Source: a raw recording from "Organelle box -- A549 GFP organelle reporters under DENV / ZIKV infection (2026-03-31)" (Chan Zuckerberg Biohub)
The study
Live A549 human lung adenocarcinoma cells, each well carrying one GFP-tagged organelle marker, are filmed uninfected or after Dengue or Zika virus is added. Filming began a few hours after virus was added to the infected wells; no dose is given.

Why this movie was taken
It is one uninfected control field (well A2) among 17 control fields (wells A2, B2), with 9 Dengue (C2) and 9 Zika (D2) fields for this marker. The collection allows organelle and cell appearance to be compared across conditions; this field was not chosen for what it shows. Left: GFP-TOMM20 (mitochondrial outer membrane), a maximum projection that may not span the cells' whole depth, reduced in size, gamma 0.7, fixed contrast; the brightest parts can saturate. Right: label-free phase of the same field, one plane. No channel reports infection. Spinning-disk confocal, 0.352 µm per pixel. Only 4 frames, at 0, 6, 12 and 18 h after the first, so cells can move, divide or detach unseen between frames. Bleaching, drift and focus are uncorrected. Fields of one well may overlap and are not independent replicates.

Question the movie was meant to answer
Without virus, what do the mitochondrial marker and the cells look like over 18 h, and what, if anything, changes, as a baseline for the infected wells?

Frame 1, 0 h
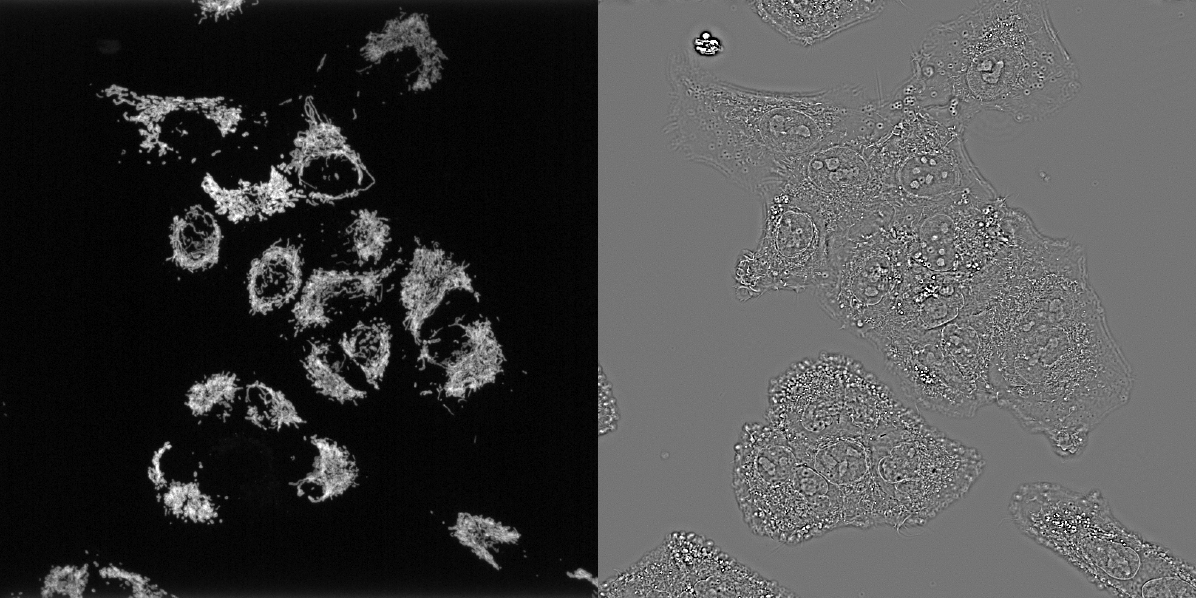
These A549 lung epithelial cells are attached, spread and gathered in cohesive islands, with mitochondrial networks typical of interphase. GFP-TOMM20 marks an import receptor in the outer membrane, so it outlines mitochondria but does not report their membrane potential or respiration. In mammalian cells generally, mitofusins and OPA1 fuse mitochondria, DRP1 divides them, and motors carry them along microtubules; network shape reflects that balance. Other work reports that Dengue and Zika shift it, toward elongation or fragmentation depending on virus and cell type. This uninfected field shows how much the networks vary and drift without virus.

At the start, most cells hold their mitochondria close to the nucleus, as rings or one-sided caps, leaving the broad lamellae seen in phase nearly empty. Neighbours already differ: one cell sends out long, looping tubules and encircles its nucleus with thin strands, while the cell beside it packs short, thick, brighter pieces. Short mitochondria are therefore not by themselves a sign of infection. Marker level varies too, and a central cell of the lower island shows almost no signal, probably from low expression. Phase shows intact nuclei with prominent nucleoli and no obvious mitotic rounding; one small, refractile body outside the islands may be a dead cell remnant.

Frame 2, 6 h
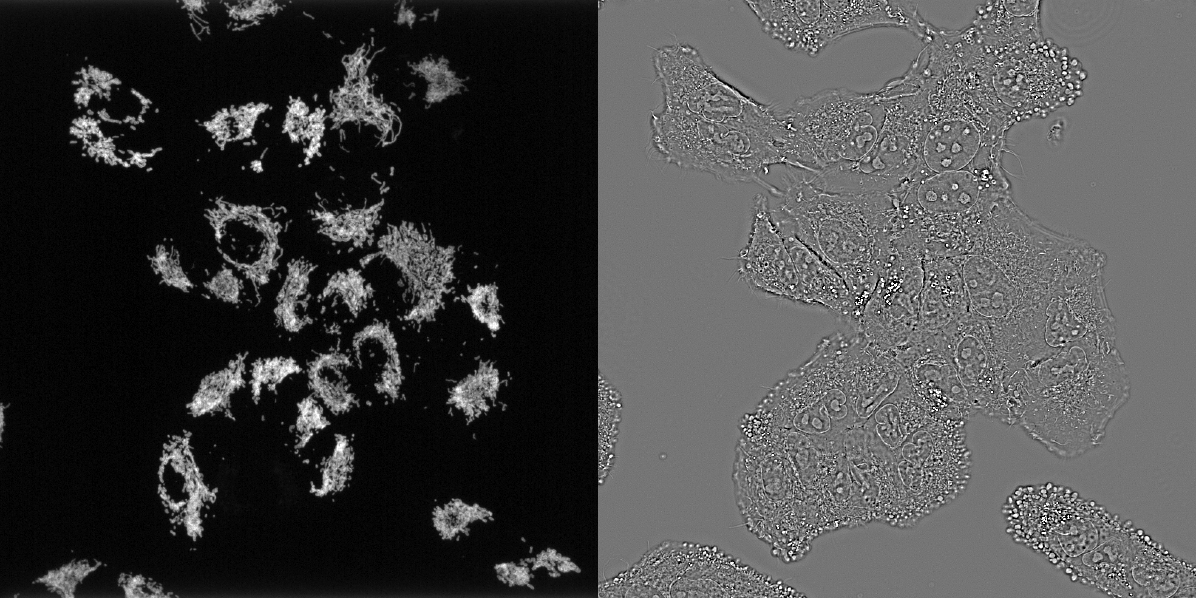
The uninfected cells have kept migrating, several have probably divided, and their mitochondria have rearranged without a shared shift toward fragmentation or elongation. The two islands, separate at first, now touch, so cell crawling alone changes who neighbours whom. More labelled networks are in view, from division, entry from outside the field, or both. Single nuclei have become pairs in at least three places. Near the cell with short, bright mitochondria sit two compact cells with equally short, bright mitochondria and closely apposed nuclei. The spread cell at the upper left is replaced by two nuclei inside one outline, each with its own arm of short mitochondria. In the lower island the nearly unlabelled cell's single nucleus is replaced by two, flanked by equally faint signal. At the left edge, where one cell had a ringed nucleus, two small networks now lie side by side, perhaps a fourth case. Mitosis itself fell between frames. In mammalian cells generally, mitochondria are divided between daughters, which could explain why each pair looks alike.

The neighbour with long, looping tubules still has them, though its network has shifted to one side of the nucleus, so cell-to-cell differences can last at least 6 h. The upper-right cell has drawn in its broad lamella; its edge is now beaded and its mitochondria are more compact. The cause is unclear, but such retraction also occurs without virus.

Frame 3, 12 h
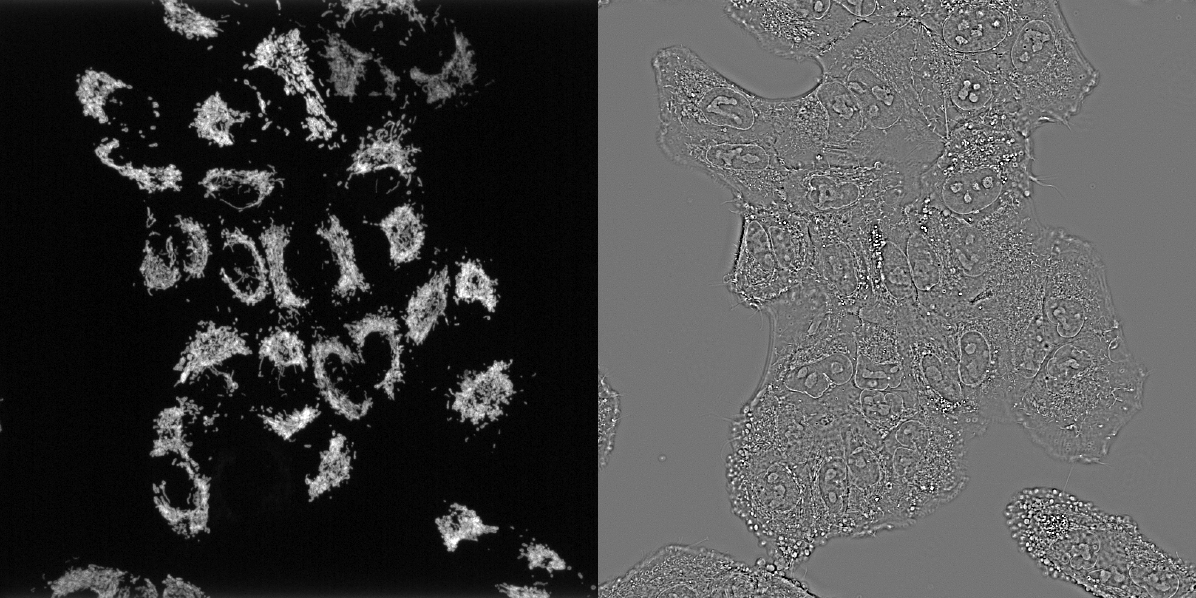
The uninfected cells keep crawling and sorting themselves into a tighter sheet, and the field shows no shared move toward fragmentation or elongation. The bottom-edge cells now touch the main island through a narrow bridge. The probable upper-left daughters have drawn apart, each with its own short-mitochondria network, which favours a completed division. At the upper right, broad, smooth lamellae have replaced the beaded edge, and two dim networks lie where there was one. Division of the retracted cell would explain this, but a neighbour could equally have crawled in: a scrap of similarly dim mitochondria already sat at the field's edge at 6 h, and one nucleus still has the earlier cell's cluster of bright, round nucleoli while the other differs. It is therefore unsure whether the retracted cell itself respread.

The suspected daughters with short, bright mitochondria still have closely apposed nuclei; one network is compact, while the other has spread into separate, thick pieces. That morphology has thus persisted about 12 h without virus. The cell with looping tubules can no longer be identified: a network with a few long strands lies above a nucleus farther down, but this nucleus could as well belong to the neighbour whose nucleoli look the same. Elsewhere, networks have reshaped into bars, crescents and rings beside nuclei, probably as microtubules and cell shape rearrange. Phase shows no obvious new death.

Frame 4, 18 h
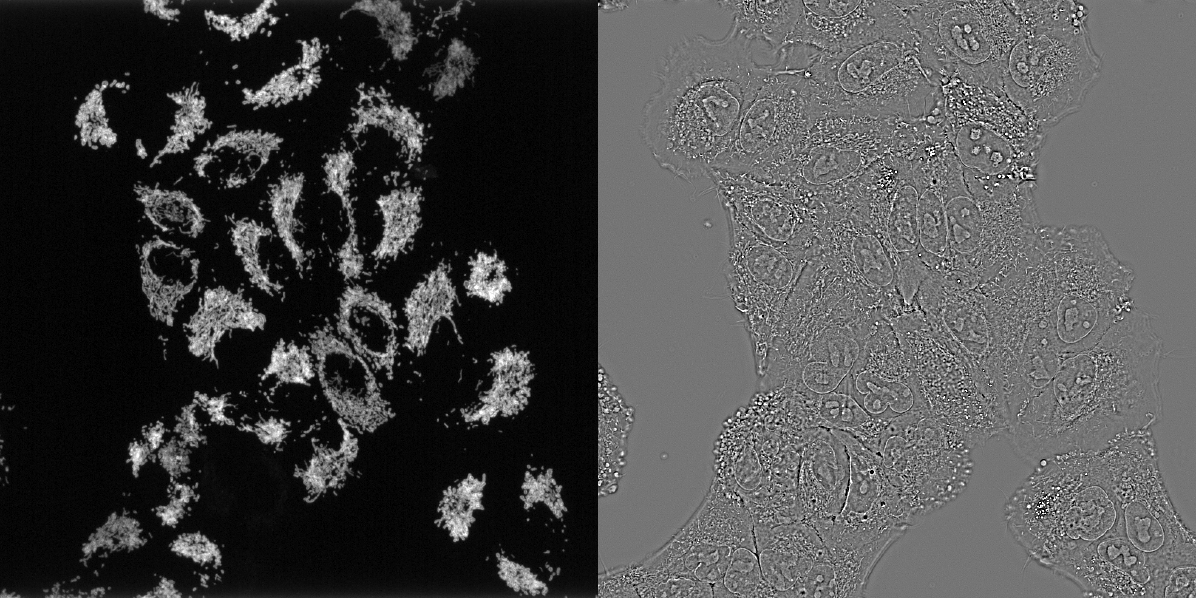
The uninfected cells are closing into a more continuous sheet, covering nearly 70% of the field. Cells from the bottom edge have broadened their narrow bridge into a wide junction, and the lower-right group has crawled up to meet the main island; both bring their mitochondria with them, so the extra labelled networks owe at least something to migration.

Mitochondria have again moved around nuclei without a shared change in length. Two adjoining crescents now form fuller rings around their nuclei, a left-hand pair also surrounds its nuclei, and another network is drawn thin between two masses alongside a nucleus, probably as neighbours and microtubules reshape its cell. In the lower left, mitochondria lie in separate clusters around a nucleus, though phase shows the cells still attached. The clusters differ in brightness, so they may come from more than one crowded cell rather than from one network breaking up.

The cells at the upper left still have short mitochondria and well separated nuclei, but two probable daughter pairs shared this corner and only three of their four networks can be placed with any confidence. Whether the pair with closely apposed nuclei has parted is therefore uncertain. The dim upper-right pair stays dim. No mitosis or clear death is visible. Redistribution, local clustering and short mitochondria thus belong to the uninfected baseline; infected wells need comparison across many cells.

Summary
These uninfected A549 cells stay attached, migrate and probably divide, and their mitochondria reshape with them. GFP-TOMM20 shows where the outer membrane lies. In mammalian cells generally, fusion, fission and microtubule transport set the network's form.

At 0 h, cells form separate islands, with mitochondria in rings or caps beside nuclei and few in the lamellae. Long, looping tubules and short, thick pieces occur in adjacent cells. By 6 h the islands touch, at least three cells (one with short, bright mitochondria, one spread at the upper left, one nearly unlabelled) have probably become pairs, and the upper-right cell has retracted. By 12 h smooth lamellae and two dim networks occupy that corner, through division or arrival of a neighbour, and bottom-edge cells touch the main island. By 18 h that contact is broad and the lower-right group has joined too. Some crescents have become rings, and one lower-left region holds separate clusters.

Cells cover about 50% of the field at 0 h and 69% at 18 h, and visible networks rise from about 20 to about 30 through entry, probable division or both. No mitosis was caught and no clear new death seen.

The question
Partly answered. In this field, cells remain attached with intact nuclei while the island fills in, and mitochondria move around nuclei without a shared shift in length: the resolved tubule segments average 2.4–2.6 µm at every time, though crowding and projection make this a coarse measure. Three other control fields, one from this well and two from the other control well, fill in likewise (from 55–58% to 72–86% cover) with segment lengths as steady. Some individual networks may change: lower-left clusters appear at 18 h, and the long loops, plain at 0 and 6 h, are no longer evident at 18 h, but neither cell can be followed securely. Crowding rises too, so infected wells need comparison at matched time and density. Four frames cannot give fission and fusion rates or mitochondrial function, a few fields give only a rough range of normal variation, and this field contains no infected cells for comparison.

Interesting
Low TOMM20 signal persists. The nearly unlabelled lower-island cell has one nucleus at 0 h and two from 6 h on, with equally faint signal beside both; the upper-right corner also keeps dim cells throughout. This could mean stable, inherited low tag expression rather than fewer mitochondria. I am fairly sure of the dimness, less of the lineage and cause. Antibody staining for total TOMM20 and a second mitochondrial protein, with frequent imaging, would test it.

Short and looping mitochondria coexist in adjacent cells at 0 and 6 h. They could reflect cell-cycle stage, fission–fusion balance or tag level. The contrast is clear; its cause is unknown. Frequent imaging with a cell-cycle reporter, photoactivation to measure fusion, and DRP1 inhibition could separate these.

The upper-right cell retracts with a beaded edge at 6 h, and by 12 h smooth lamellae and two dim networks lie there. It may have rounded toward division, paused in migration and respread, or been joined by a similarly dim neighbour from the field's edge. The retraction is clear; what followed is not. Imaging every few minutes with chromatin and actin markers would test it.

